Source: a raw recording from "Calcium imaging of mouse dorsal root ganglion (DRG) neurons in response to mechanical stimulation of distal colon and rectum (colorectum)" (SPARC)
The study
The authors keep DRGs connected to the mouse distal colon and rectum (colorectum) ex vivo, stimulate the colorectum mechanically and chemically, and record responses of sensory neurons in thoracolumbar and lumbosacral ganglia.

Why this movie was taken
It is one recording of many, collected to find which neurons in each ganglion respond to colorectal stimuli. It shows the L1 ganglion of mouse 20200828 (zymosan group). VGLUT2 sensory neurons express GCaMP6f (brighter when calcium rises); widefield. Left: fluorescence as deposited, reduced in size. Right: same field, aligned, each spot's rise over its baseline relative to its surroundings (black none, white 6%), lightly smoothed; it hides whole-field changes, and movement, focus shifts or debris can light it up. Dust may appear as rings or crescents. The stimulus, read from the file name, is probably graded distension (15 to 60 mmHg); onset times are not recorded. One frame in 7 of 1225 was kept (175 frames), so brief events can be missed. No time stamps or scale; complete recordings in this series last about 30 to 35 s. Only a small share of a ganglion's neurons serve the colon. Nobody chose this recording for what it shows, so it may be uneventful.

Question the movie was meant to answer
Do any neurons in this ganglion change their calcium signal during the recording, and if so which, when and for how long?

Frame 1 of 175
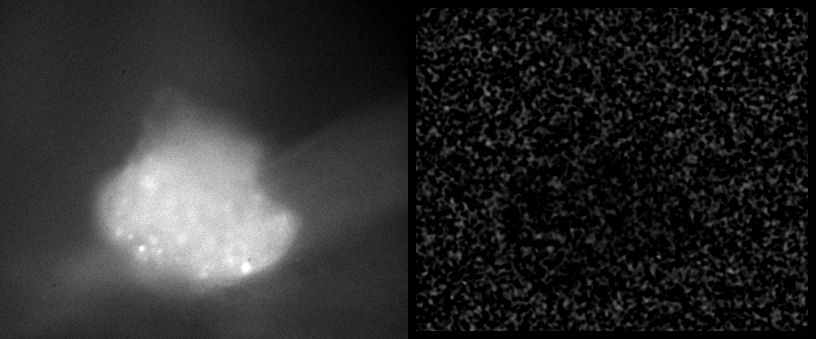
The L1 dorsal root ganglion holds the cell bodies of sensory neurons, a few of which send an axon branch to the colorectum and another toward the spinal cord. When distension stretches the gut wall, mechanosensitive endings depolarize and fire. Spikes that invade the soma open voltage-gated calcium channels there, and GCaMP6f in the VGLUT2 neurons brightens, then dims over roughly a second or more as calcium is cleared. Graded pressure should therefore show which somata serve the colon and at what threshold. This mouse is from the zymosan group; in other work, intracolonic zymosan sensitizes colorectal afferents, but a single recording cannot show that.

At this moment the ganglion appears quiet. Its packed neurons give a diffuse glow, blurred by out-of-focus cells, with dimmer bands leaving it that are probably nerve or root. A few small, sharp bright spots along one margin are probably superficial neurons with strong reporter expression or high resting calcium, perhaps injured; brightness alone does not make them active. The relative-rise map shows only fine speckle inside and outside the ganglion, with no soma-sized rise, so no neuron stands out as responding yet.

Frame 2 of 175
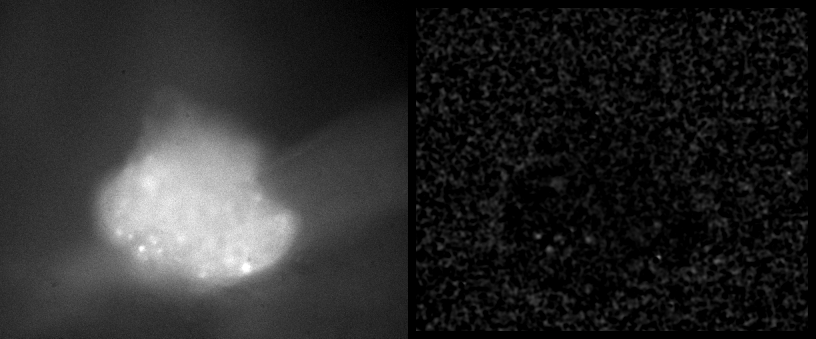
No neuron gives a convincing calcium response yet. Several of the small bright somata along the ganglion margin, and a neighbour slightly deeper in, look a little crisper, and faint specks appear on the relative-rise map at or beside them. Distension could recruit a few colonic afferents together, and spikes reaching their somata would brighten GCaMP6f there. However, these specks are weak and mostly smaller than a soma, and they favour cells that were already bright. The edge of the attached nerve also looks sharper, which somatic calcium entry would not explain, so a slight focus shift or movement of the ganglion is more likely.

The rest of the ganglion keeps its diffuse glow. A real response would have to persist or grow in one soma and then decay as calcium is cleared, so the marginal cells are candidates to follow, not yet responders.

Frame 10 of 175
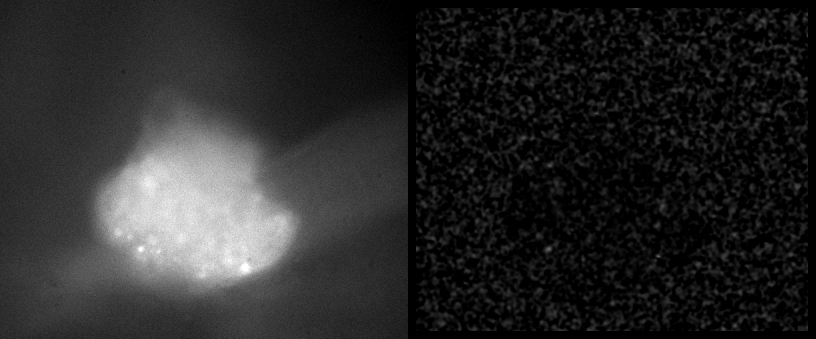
The ganglion still shows no convincing calcium response over this interval, probably about 1.5 s if the recording has the usual length. The faint rises at the marginal neurons fade together within the first few frames instead of growing, so those cells lose support as candidates. Synchronous afferent firing followed by calcium clearance could look similar, but these rises were weak, smaller than a soma and confined to already bright cells, so a small settling of tissue or focus fits better. The thin speck near the opposite end of that margin lies beside a dark dust spot and does not fill a cell.

From frame 9, however, the whole ganglion begins to slide, by only about a tenth of a soma's width so far. Something is probably tugging on it through its attached nerve, and filling the colorectum would do that, so this could be the start of a stretch; handling or drift could look the same. If it is a stretch, no visible afferent has yet fired enough to raise somatic calcium.

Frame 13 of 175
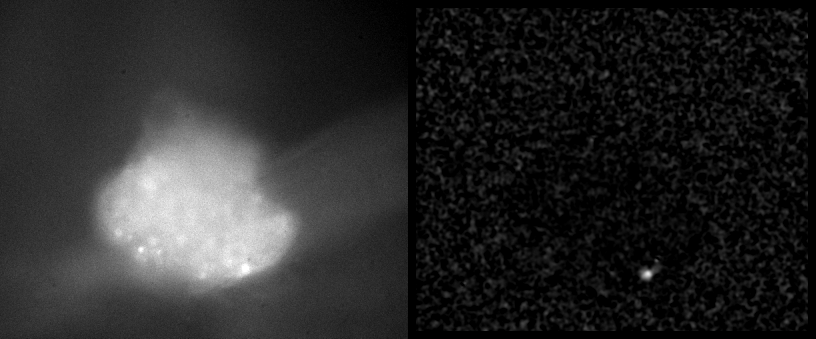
A single neuron at the ganglion margin now gives the first convincing calcium response. Its GCaMP6f fluorescence rises at frame 11 and climbs to about 7% above its surroundings by frame 13, probably within about half a second. The compact, soma-sized rise sits beside the very bright marginal neuron, which does not itself brighten, so the responder is a dimmer neighbour nearer the ganglion edge.

The stepwise climb fits a train of spikes invading the soma, each adding calcium faster than pumps and buffers remove it. It begins only one or two kept frames after the whole ganglion started to slide. The slide is about a tenth of a soma's width and the rise survives compensation for it, so movement does not create the signal; it does probably create the weak tail across the bright neuron.

The close timing suggests that one event moved the tissue and fired the cell. A colonic afferent recruited by distension would behave so, but a direct tug on the ganglion or chance spontaneous firing remains possible.

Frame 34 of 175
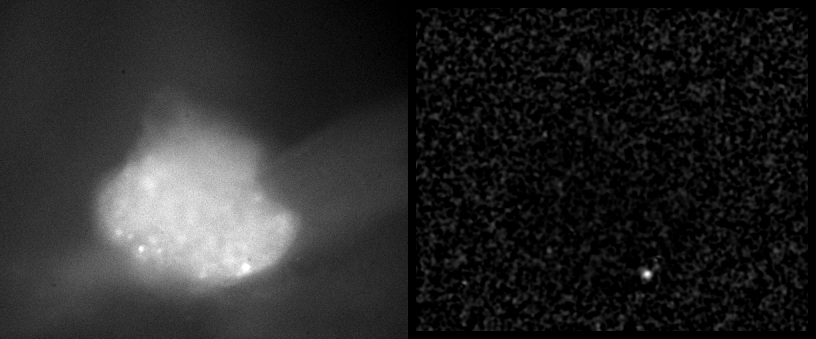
The responding neuron loads with calcium, partly clears it, then loads again. Its GCaMP6f signal climbs to about 13% above its surroundings at frames 22 to 23, sinks unevenly to about 4% by frame 32, and is back to about 7% at frames 33 and 34. If the recording has the usual length, this spans about 4 s, with the fall taking about 1.5 to 2 s. Firing probably slowed enough for pumps and buffers to outpace calcium entry, then a new burst reversed the balance.

The ganglion stays displaced by a steady amount through most of this swing, so the fall is not a shift out of place. If the displacement marks a held stretch of the gut wall, the fall would fit adaptation of a mechanosensitive ending. The reload begins at frame 33, just before the ganglion starts sliding back at 34, so an off-response to release could contribute but would not explain its start. Spontaneous bursting could also produce the swing.

The rise stays compact and in place, which supports one soma. No other neuron shows a sustained rise.

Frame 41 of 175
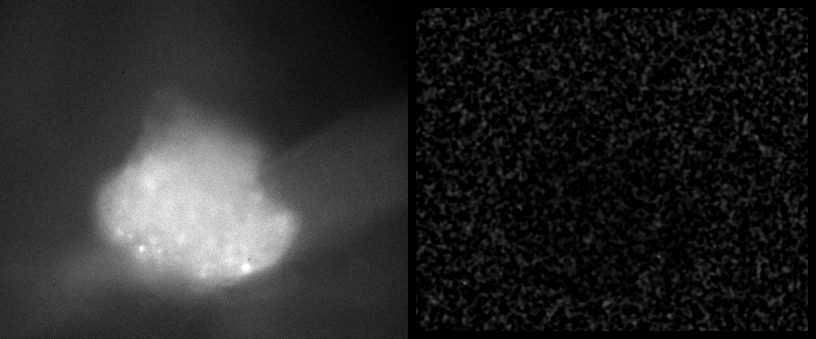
The responding neuron has stopped loading calcium and cleared what it had. Its GCaMP6f signal is still high at frame 35, dims from frame 36, is faint by frame 39 and is lost in the background by 40 to 41, a fall of about 1 s if the recording has the usual length. The whole episode therefore lasted about 5 s. This decline is faster and more complete than the earlier partial fall, so some firing probably continued during that dip, whereas now spiking has nearly or fully ceased and pumps, exchangers and buffers work unopposed.

The clearance follows closely on the ganglion's slide back to its starting position around frames 34 to 36. If the slide reports a stretch of the gut, release of that stretch is the simplest reason for the firing to stop, and the neuron has fired through nearly all of it. The signal keeps falling after the ganglion is back in place, so the return movement does not by itself explain it. No other neuron responds.

A spontaneous burst ending by chance at this time remains possible. A repeat response in this cell would be informative.

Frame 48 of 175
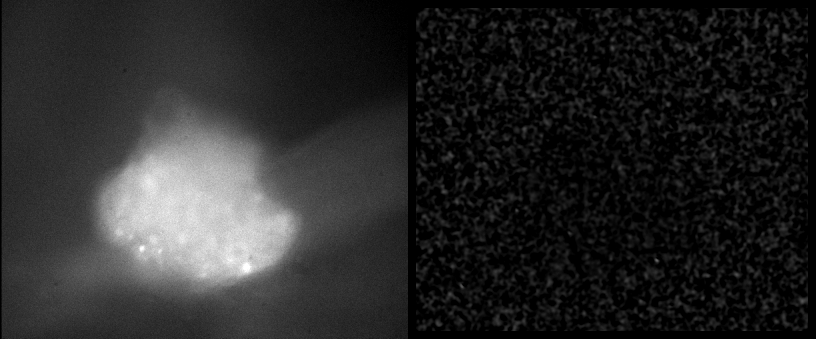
The ganglion is tugged again, but the responding neuron stays at or near its calcium baseline. From frame 42 the whole ganglion slides the same way as before and a little farther, about a sixth of a soma's width, and is held there through frame 48. If the first slide marked a stretch of the gut wall, this is probably a second and stronger one. Yet no soma-sized GCaMP6f rise appears over about 1.3 s, if the recording has the usual length, in the cell that answered the first slide within a fraction of a second. Isolated spikes could still go unseen.

This silence has two uses. It shows that sliding of the tissue alone does not light up this soma, which strengthens the first episode as a real calcium response. It also argues against a simple threshold afferent, which should fire at least as well to a stronger stretch; the ending may have adapted, or may sense something other than steady wall tension. The small speck by the bright neighbour is dust the tissue slides under. Every other neuron remains quiet.

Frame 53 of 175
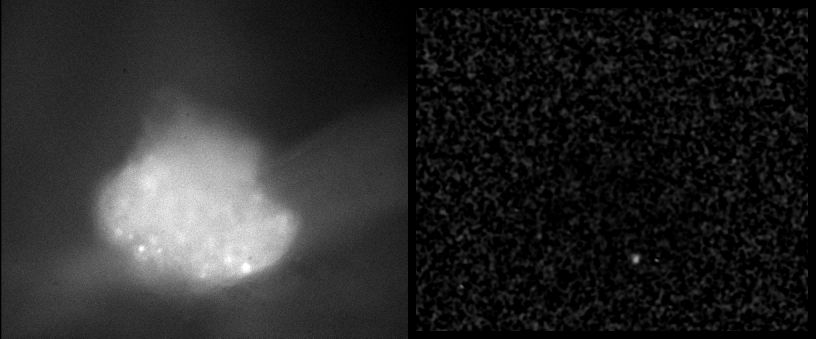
A second neuron now begins loading calcium, while the first stays quiet. The new responder lies about two soma widths deeper in the ganglion, and it coincides with a moderately bright spot in the raw fluorescence. Its GCaMP6f signal is barely above baseline at frame 50, then reaches about 2% at 51 and 4% at 53, a climb of about half a second to a second if the recording has the usual length. That fits a spike train adding calcium faster than the soma clears it.

The ganglion has been held in its second, larger displacement since frame 42, so this cell starts about 1.5 s after the slide rather than with it. A high-threshold ending could need wall tension to build before it fires, since it ignored the weaker first slide; a delayed or spontaneous discharge could look the same. The displacement is steady during the climb, so movement does not explain it.

The two cells therefore respond at different times. If both serve the gut, they are probably reading different parts or aspects of the stimulus.

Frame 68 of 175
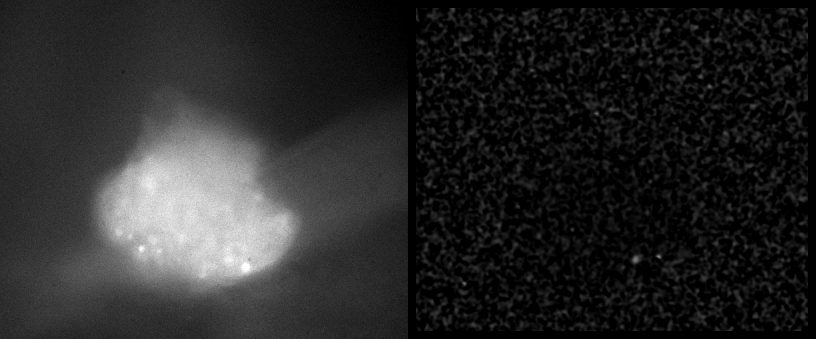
The second, deeper neuron completes its calcium load and clears about half of it, while the first responder stays at baseline throughout. The deeper cell's GCaMP6f signal rises to about 6% above its surroundings at frames 57 to 60, then falls to about 2.5% by 65 and 66, a decline of roughly a second if the recording has the usual length. At 67 and 68 it sits at about 3% instead of falling further, so sparse residual firing probably still lets in some calcium.

The decline begins at about frame 61, while the ganglion is still held in its displaced position; the ganglion slides back only at 67. If the displacement marks a held stretch, the cell's firing slowed before release, which fits an ending that adapts to steady tension. The brief hold at 67 and 68 coincides with the release, but it is close to frame-to-frame variation and does not establish an off-response.

The first neuron has now let a whole displacement pass without a detectable response, so it is not simply following the size of the tug. No third neuron responds.

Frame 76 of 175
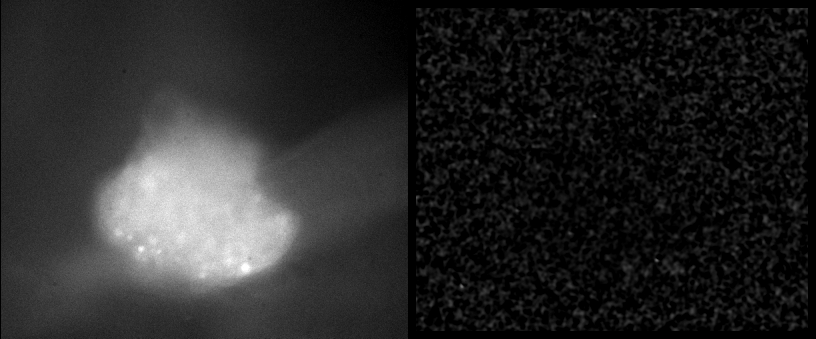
The second, deeper neuron finishes clearing its calcium load. Its GCaMP6f signal falls from just under 3% at frame 69 to about 1% by 72 and is lost in the background from about 73 to 75, with the ganglion back in its resting position. Its firing has stopped or become too infrequent to detect, and pumps and exchangers remove what remains. Its episode, from about frame 50 to 72, lasted roughly 4 to 4.5 s if the recording has the usual length, and it outlived the ganglion's displacement by about a second, as slow clearance of somatic calcium would predict.

The first responder remains at baseline, now for about 6 s.

At frames 75 and 76 the ganglion begins to slide again, in the same direction as before. A faint, broad haze near the bright marginal neuron appears with it and barely exceeds the speckle, so it is more likely movement than a deeper neuron responding. If the slides mark stretches of the gut, a third one is starting.

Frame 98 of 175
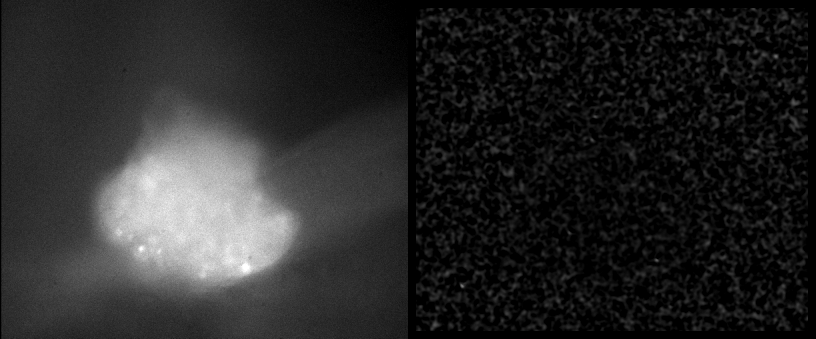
The first responder fires its second episode, shorter than its first, just as the ganglion is tugged a third time. Its GCaMP6f signal starts up at frame 77, about two kept frames after the slide begins at 75. It reaches 5% at 78, eases, climbs to about 8% at 82 and 83, then falls to about 2.5% by 86 and near baseline by 88, with at most a weak residue for a few frames more. The episode lasts about 2 s if the recording has the usual length. The neuron had been quiet for about 6 to 7 s, through a whole earlier displacement.

The ganglion is held displaced, now by about a fifth of a soma's width, through frame 98, so the firing stops roughly 2 s before the tug is released. If the tug marks a stretch, this cell is responding to its onset and then adapting. Two quick responses to slides make pure coincidence less likely, but the missed slide leaves its coding irregular.

The deeper second neuron is silent this time. The transient hazes do not develop into a response, and no other neuron responds.

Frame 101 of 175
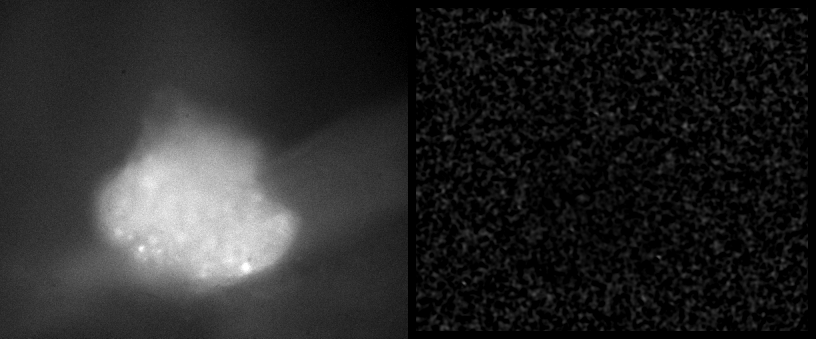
Both responding neurons stay at their calcium baseline through this short interval, about half a second if the recording has the usual length. The ganglion, meanwhile, slides back to rest at frames 99 to 101, ending the third displacement. Neither cell fires as it returns, so release of the tug does not excite them here; isolated spikes could go undetected.

The first neuron cleared most of its second load by about frame 88, so it has been quiet for roughly 2 s, most of that while the ganglion was still displaced. The release therefore did not end its firing, which had already stopped; adaptation of the ending fits better, although a self-limiting burst would look the same. The deeper neuron has been quiet since about frame 73, roughly 5 to 6 s, and did not join the third displacement at all.

The small speck by the bright neighbour weakens as the ganglion returns, as expected for dust the tissue slides under. No other neuron shows a sustained GCaMP6f rise.

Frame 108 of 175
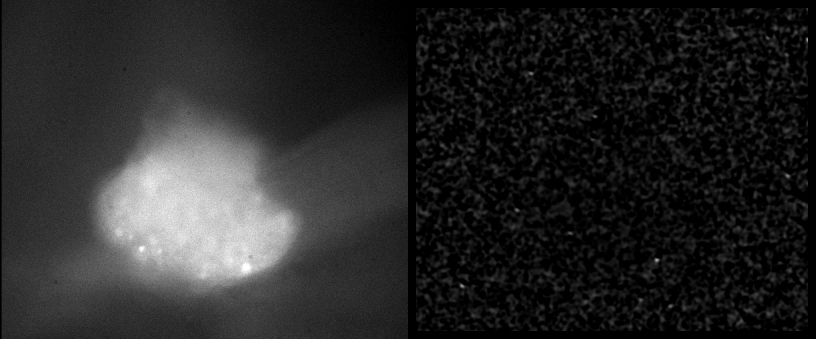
Both responding neurons stay at their calcium baseline for another 1.3 s or so, if the recording has the usual length, while the ganglion rests until frame 106. The first neuron's silence since its second episode now totals roughly 3 to 4 s, still well short of the 6 to 7 s that separated its first two episodes. A regular intrinsic rhythm is therefore not supported, and sparse spikes could still go undetected.

At frames 107 and 108 the ganglion is tugged a fourth time, by about a third of a soma's width, the largest slide so far. Several pinpoint rises appear at once, some well outside the ganglion where there are no somata; they lie at fixed dust that the tissue slides under, not at neurons filling with calcium. The four slides share a direction, last similar times and grow in size. That is what rising steps of colorectal distension pulling on the attached nerve would produce, although no pressure record confirms it. By frame 108 neither neuron has clearly answered this one.

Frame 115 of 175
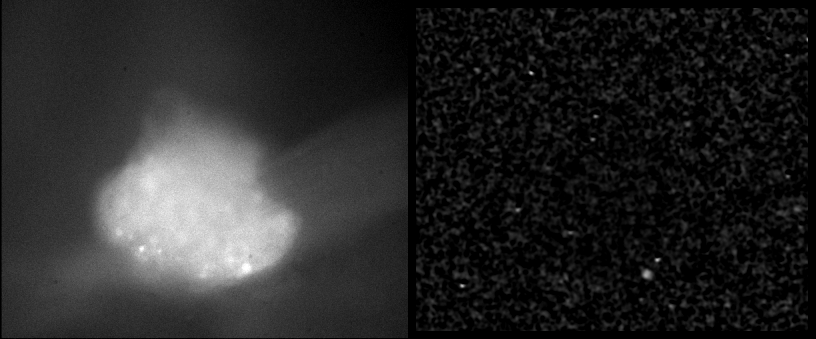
The first responder starts its third episode, just after the largest tug on the ganglion. Its GCaMP6f signal is at baseline at frame 108, jumps to about 4% at 109 and 5% at 110, then sags to about 2% by 113 and recovers to about 6% by 115. That dip and recovery exceeds the cell's resting variation, so its firing probably waxes and wanes, with calcium entry and clearance alternately ahead.

The onset comes about two kept frames after the slide began at 107, roughly 0.4 s if the recording has the usual length. This is the third of four slides that the cell has answered this quickly, which favours an evoked response over spontaneous firing. The gap since its last episode, about 3.5 to 4 s, was shorter than the 6 to 7 s before that, because the cell missed the second slide altogether. A stretch-sensitive colonic afferent is a reasonable reading; firing caused directly by traction on the ganglion or nerve cannot be excluded.

The ganglion's displacement is steady while the soma varies, so movement does not explain the changes. The deeper neuron stays silent and no other neuron responds.

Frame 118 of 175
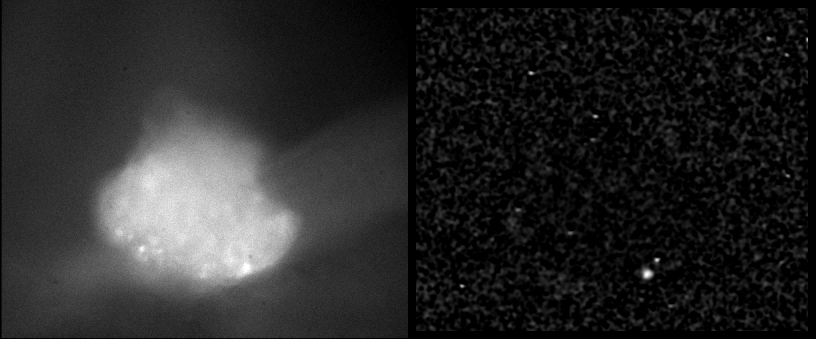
The first responder's third episode intensifies abruptly. The soma's GCaMP6f signal falls to about 2.5% above its surroundings at frame 117, then jumps to nearly 10% at 118, within a single kept step of about 0.2 s if the recording has the usual length. This is the largest one-step rise the cell has shown. Moderate, uneven firing since frame 109 had kept calcium entry and clearance roughly matched; a sudden run of closely spaced spikes would then add calcium much faster than it is removed.

The cell's second episode also had a first, smaller peak followed by a larger one, so this two-stage course may be a repeated feature of its response. Its first episode climbed differently, so the pattern is not fixed.

The ganglion stays displaced by a constant amount across the jump, so no new tug or shift accompanies it. If the displacement marks a held stretch, the surge arises during the hold, perhaps from a local change in wall tension or from irregular discharge of the ending. The deeper neuron stays silent, and no other neuron responds.

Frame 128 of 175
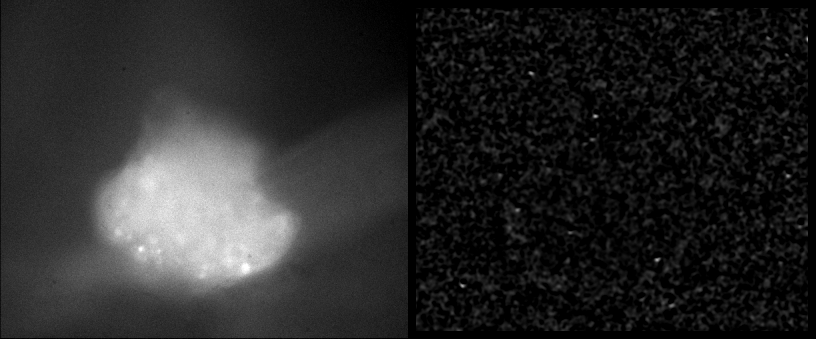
The first responder's third episode fades and the soma clears most of its calcium. GCaMP6f signal is near its peak through frame 119, falls from 120 to about 4% by 122 and 123, lingers near 2% at 125 to 127, and is close to background by 128. Most of the fall takes somewhat under a second if the recording has the usual length, with a slower tail. Fast then slowing decay is what clearance does after spiking stops, so the intense run behind the jump at 118 was probably brief; a few late spikes could also have prolonged the tail.

This episode, from about frame 109 to 127, lasted roughly 3 to 4 s, longer than the second and shorter than the first, so its responses do not simply keep shortening. The ganglion remains fully displaced as the signal falls. If the displacement marks a held stretch, firing has declined during the hold, as it did in the second episode, which fits an adapting ending.

The dust specks hold steady meanwhile. A faint, broad haze at the opposite ganglion margin stays near the speckle level, so it does not count as another responder.

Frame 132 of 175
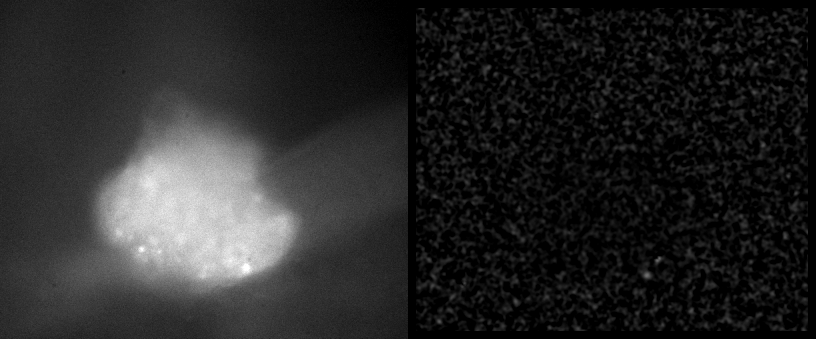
The first responder loads with calcium again almost at once, so its fading at 128 now looks more like a brief pause. GCaMP6f signal in the soma is close to background at 128 and 129, jumps to about 5% at 130 and holds near 4% at 131, a rise within roughly 0.2 s if the recording has the usual length. The peak stays below those of the cell's earlier episodes, so this is probably a short or sparse run of spikes. It starts while the ganglion is still steadily displaced, about 22 kept frames into the fourth tug, so it is better read as late firing within the same response than as an answer to a new movement.

At frame 132 the ganglion slides most of the way back to rest, and the scattered dust specks fade in that same frame. The soma dims to about 2% at the same time. If the displacement marks a stretch, its release probably ended the firing and left the soma to clear its calcium. The slide could also distort the reading slightly, but the rise itself came before it. The deeper neuron and all others remain quiet.

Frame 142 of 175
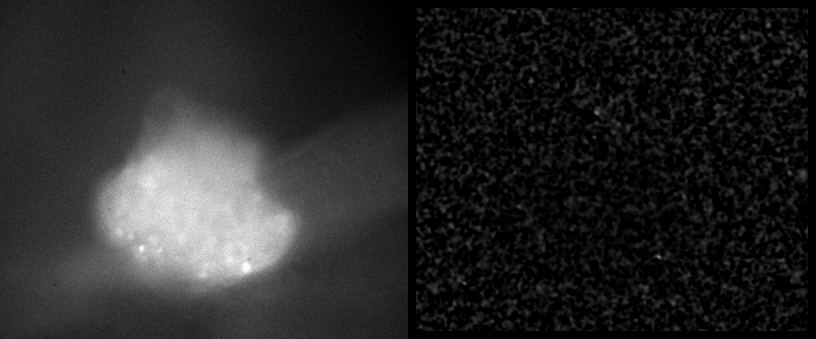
The first responder has ended its small late burst and returned to its calcium baseline. The soma is still slightly raised at frame 133, is close to background by 134, and shows no clear GCaMP6f rise through 142, about 1.5 s of quiet if the recording has the usual length. The whole pulse, from about frame 129 to 133, lasted only about 0.7 to 1 s. A few spikes probably added a small calcium load that pumps and buffers removed quickly.

The ganglion settles fully back to rest by about frame 134 and stays there, so only faint, slightly shifted dust specks remain. The signal was lost just as the tug was released, much as the cell's first episode ended soon after the first release. If the tugs mark stretches of the gut, falling wall tension is the simplest explanation for the silence, though the firing was already weak and could have stopped by itself. The deeper neuron stays at baseline and no other neuron responds.

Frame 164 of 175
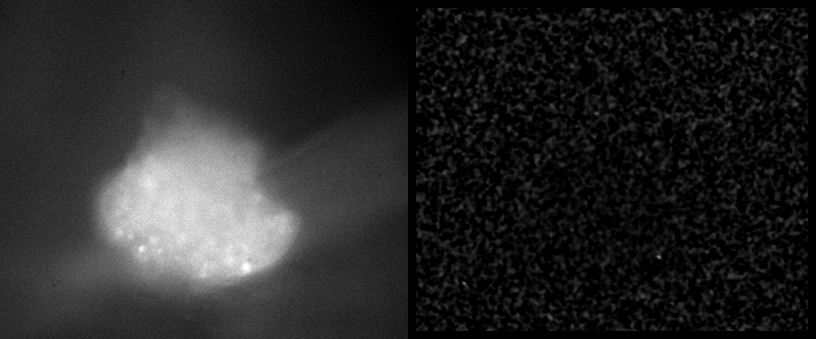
Both responding neurons stay at their calcium baseline throughout this interval, about 4 s if the recording has the usual length, and the ganglion stays at rest with no further tug. Counting from the end of its late burst near frame 134, the first neuron has been quiet for roughly 5 to 6 s. That is not yet unusual for this cell, which was silent for 6 to 7 s between its first two episodes, but that earlier silence included a displacement and this one does not. The deeper neuron has been silent since about frame 73.

An episode like any of the three main ones would have shown as a soma-sized GCaMP6f rise; a pulse as short and weak as the late burst could more easily have been missed, and so could isolated spikes. Quiet neurons in a still ganglion fit a simple reading: the stimulus that pulled on the tissue has ended, and with it the drive to these cells. A lapse in spontaneous firing would look alike. The pinpoint dust speck by the bright neighbour persists without filling a soma, and no other neuron responds.

